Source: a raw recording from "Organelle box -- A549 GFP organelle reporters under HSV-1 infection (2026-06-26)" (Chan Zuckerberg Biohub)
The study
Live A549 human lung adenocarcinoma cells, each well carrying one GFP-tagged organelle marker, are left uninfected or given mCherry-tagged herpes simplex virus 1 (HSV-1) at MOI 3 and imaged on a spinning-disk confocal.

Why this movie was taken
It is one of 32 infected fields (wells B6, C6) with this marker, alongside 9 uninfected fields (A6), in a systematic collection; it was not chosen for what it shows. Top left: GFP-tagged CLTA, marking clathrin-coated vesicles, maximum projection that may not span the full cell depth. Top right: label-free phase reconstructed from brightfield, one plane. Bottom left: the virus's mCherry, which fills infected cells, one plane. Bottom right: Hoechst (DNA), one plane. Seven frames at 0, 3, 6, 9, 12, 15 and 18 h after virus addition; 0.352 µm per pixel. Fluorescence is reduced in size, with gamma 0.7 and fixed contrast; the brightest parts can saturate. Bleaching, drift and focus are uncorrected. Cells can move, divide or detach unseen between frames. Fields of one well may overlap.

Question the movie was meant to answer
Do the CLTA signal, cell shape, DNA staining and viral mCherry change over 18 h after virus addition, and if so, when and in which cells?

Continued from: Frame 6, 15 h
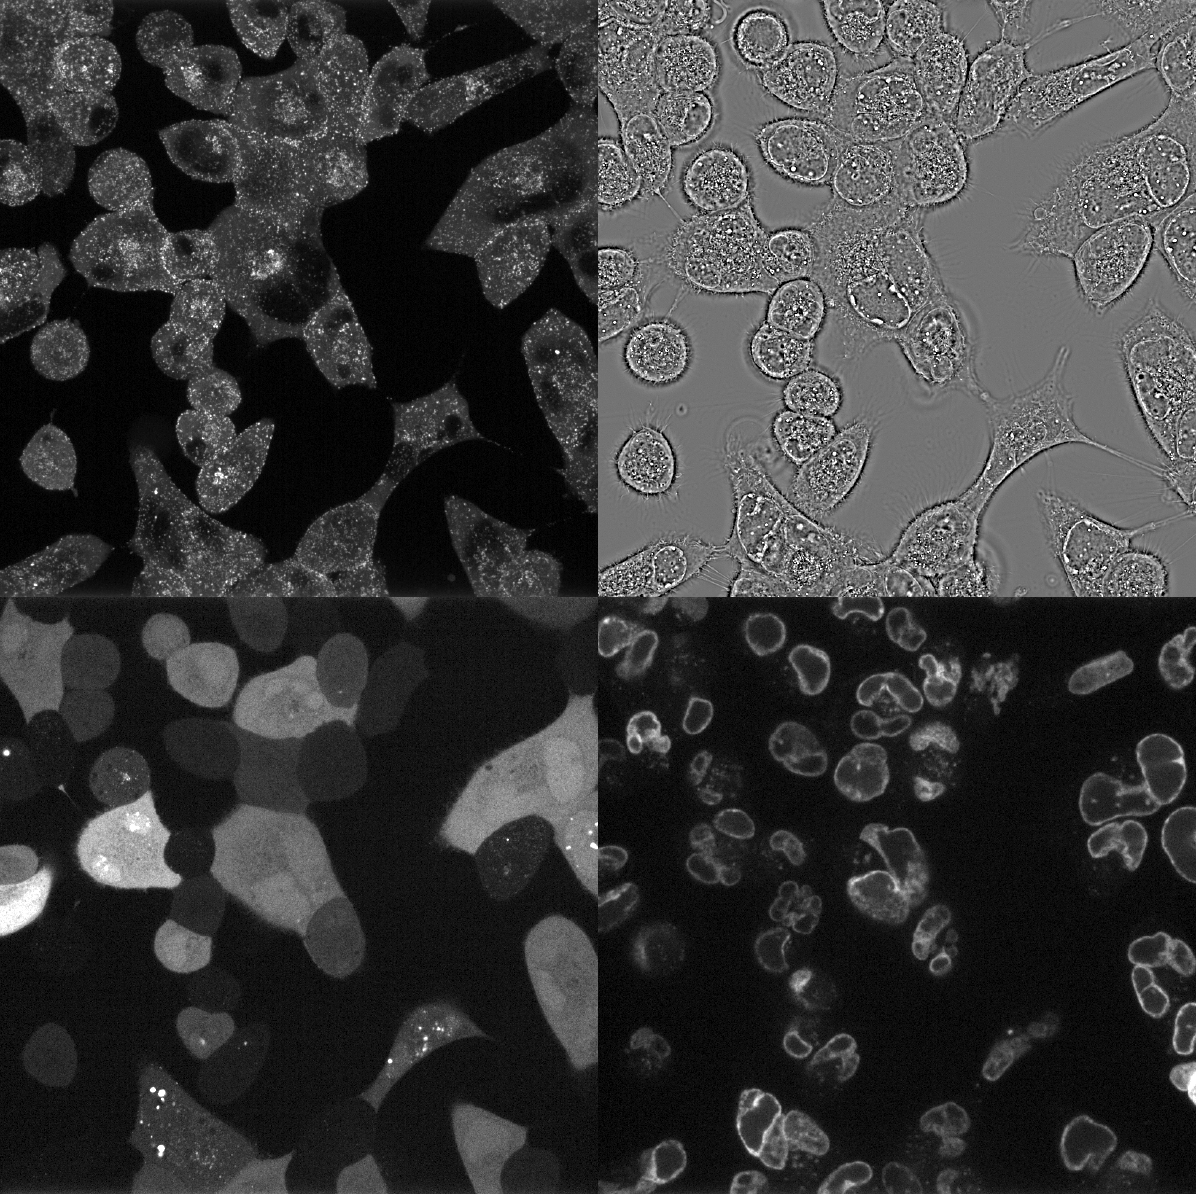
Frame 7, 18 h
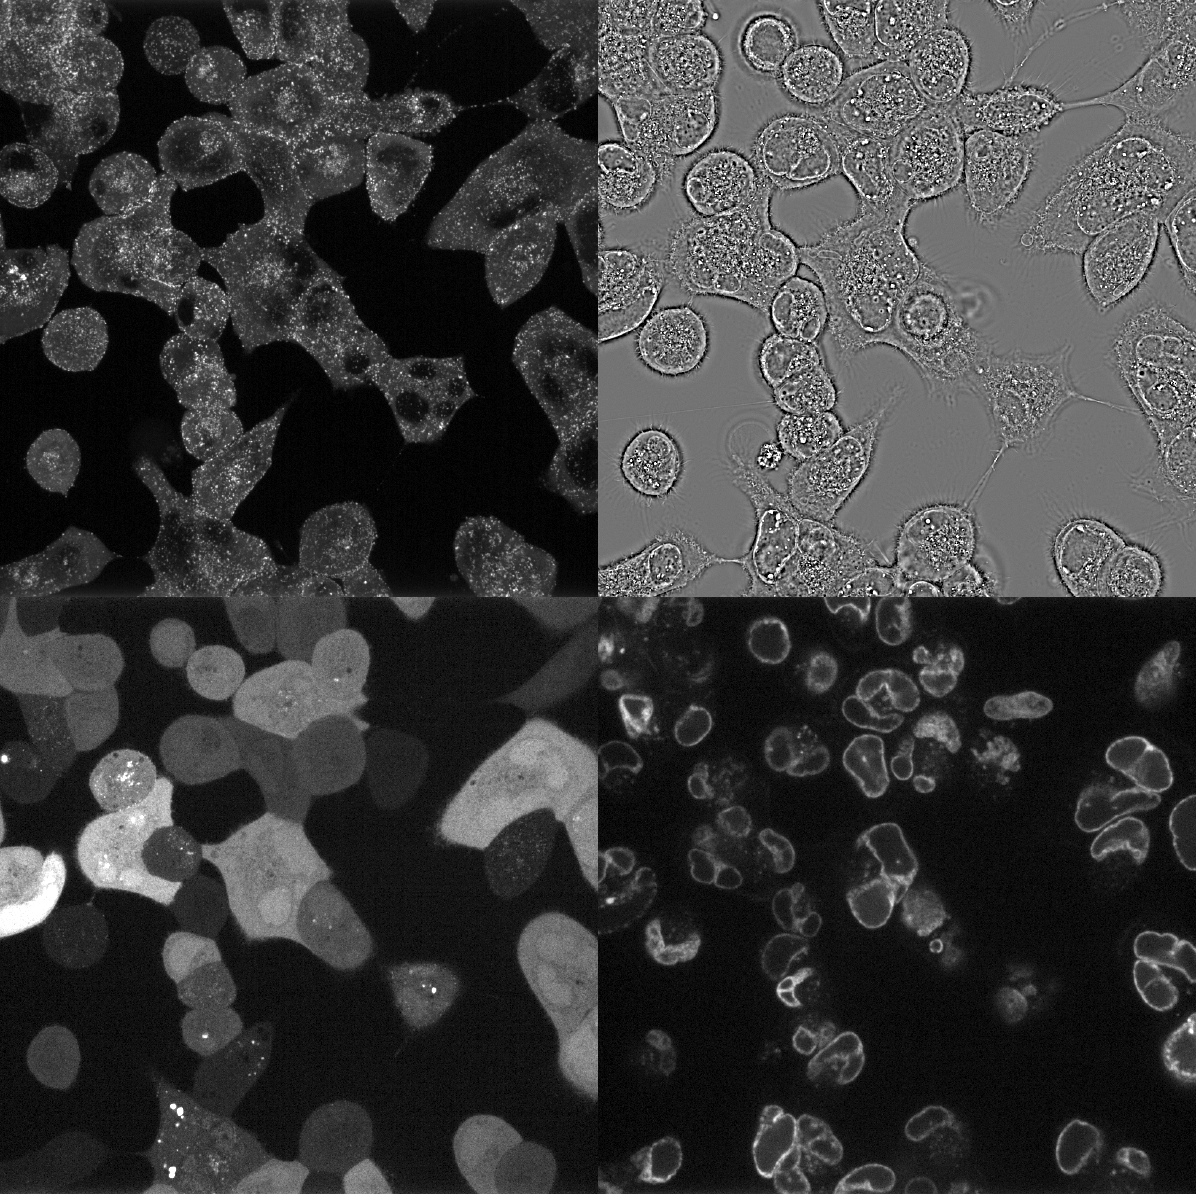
HSV-1 expression keeps rising and now reaches nearly every cell, mostly by late starters catching up. The isolated cell that rounded at 15 h with at most trace mCherry is now clearly positive, so its rounding came before strong expression. The round cell touching the angular one brightens strongly, and its small neighbour, only dim at 15 h, gains signal and foci. The brightest cells gain little, although near-saturation limits that comparison.

The multinucleate cell keeps brightening, with mCherry enriched in a nucleus, and its juxtanuclear CLTA cluster has largely broken into scattered puncta. This supports delayed Golgi or endosomal dispersal there, while some other positive cells keep clusters and puncta persist throughout.

Hoechst rims persist, consistent with sustained chromatin margination; the ragged DNA remains in an attached cell. A long upper cell is a telling exception: its mCherry is still at background, its nucleus is still filled with DNA and it keeps a CLTA cluster, yet it has contracted onto thin tethers. Contraction can therefore occur without detectable infection of that cell. Shape change is not one-way: the focus-bearing spindle has become a broader polygon, and the gaps have stopped widening. Widespread lysis is not evident by 18 h.

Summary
HSV-1 reprograms this A549 sheet asynchronously. At 0–3 h the cells are flat and nearly confluent, with CLTA in scattered puncta and juxtanuclear clusters, textured chromatin and no mCherry. By 6 h two separate cells clearly express the reporter, while many cells, including dark ones, are already retracting. By 9 h about fifteen cells are positive, gaps cover about 30% of the field, and Hoechst lies in rims or strands around dark interiors in many nuclei. This pattern fits replication compartments, known to displace host chromatin [PMC6832731], although no viral DNA or protein marks them here. Expression reaches about twenty-five cells by 12 h, most cells by 15 h and nearly all by 18 h, through late starters and brightening of earlier positives. Compact CLTA clusters become fewer from 9 h and are largely scattered by 15–18 h, probably reflecting Golgi or endosomal dispersal. Puncta persist, so clathrin coats are not generally lost. Many cells round up but most stay attached, without evident widespread lysis.

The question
Yes, for all four readouts, with timing that differs between cells. mCherry clearly appears at 6 h in two cells, spreads at 9–12 h, and reaches most cells by 15 h and nearly all by 18 h, at very uneven levels. Hoechst shifts from textured to rim-like, suggestively at 6 h and clearly in many nuclei from 9 h, including some dim or dark cells. Retraction begins by 6 h, when cell-free area rises from about 10% to 14%, and levels off near 47% at 15–18 h. Compact CLTA clusters fall to roughly a quarter of their starting number, progressively from 9 h, though some positive cells keep one. Three uninfected fields show no mCherry, almost no hollow nuclei, stable CLTA clusters and gaps that fill in, while two other infected fields show the same changes as this one. This ties the changes to infection of the culture, but not to expression in each cell. The uninfected fields started sparser and come from one well, and rounding and projection still confound CLTA.

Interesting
1. Some nuclei look hollow at 9 h while their cells carry little or no mCherry. Nuclear remodelling may precede detectable reporter, through slow accumulation or maturation. I am moderately sure: uninfected nuclei almost never look hollow, though single-plane focus varies. Staining ICP4 or ICP8 in matched cells, or blocking viral DNA synthesis with acyclovir, would test this.

2. Many mCherry-dark cells retract by 6 h, and one cell still dark at 18 h, with a filled nucleus, contracts too. Uninfected fields stay spread, so handling or light stress alone is unlikely; early viral proteins below detection, or signals and lost contacts from infected neighbours, could act. The retraction is clear, its cause uncertain. UV-inactivated virus and early-protein staining would separate these.

3. Bright mCherry foci form in several cells, some with weak diffuse signal, and in several of them most foci lie inside hollow nuclei, from fine granules at 6 h to large foci at 9 h in one cell. This argues against lysosomes or swallowed debris there. Nuclear aggregates or viral assembly sites are possible: some fluorescently tagged HSV-1 capsid proteins aggregate in nuclei [PMC3432071], but how mCherry is attached in this virus is not stated. A few cells also have foci outside the nucleus. Co-staining for capsid protein and ICP8, with LAMP1 for the cytoplasmic foci, would test these.

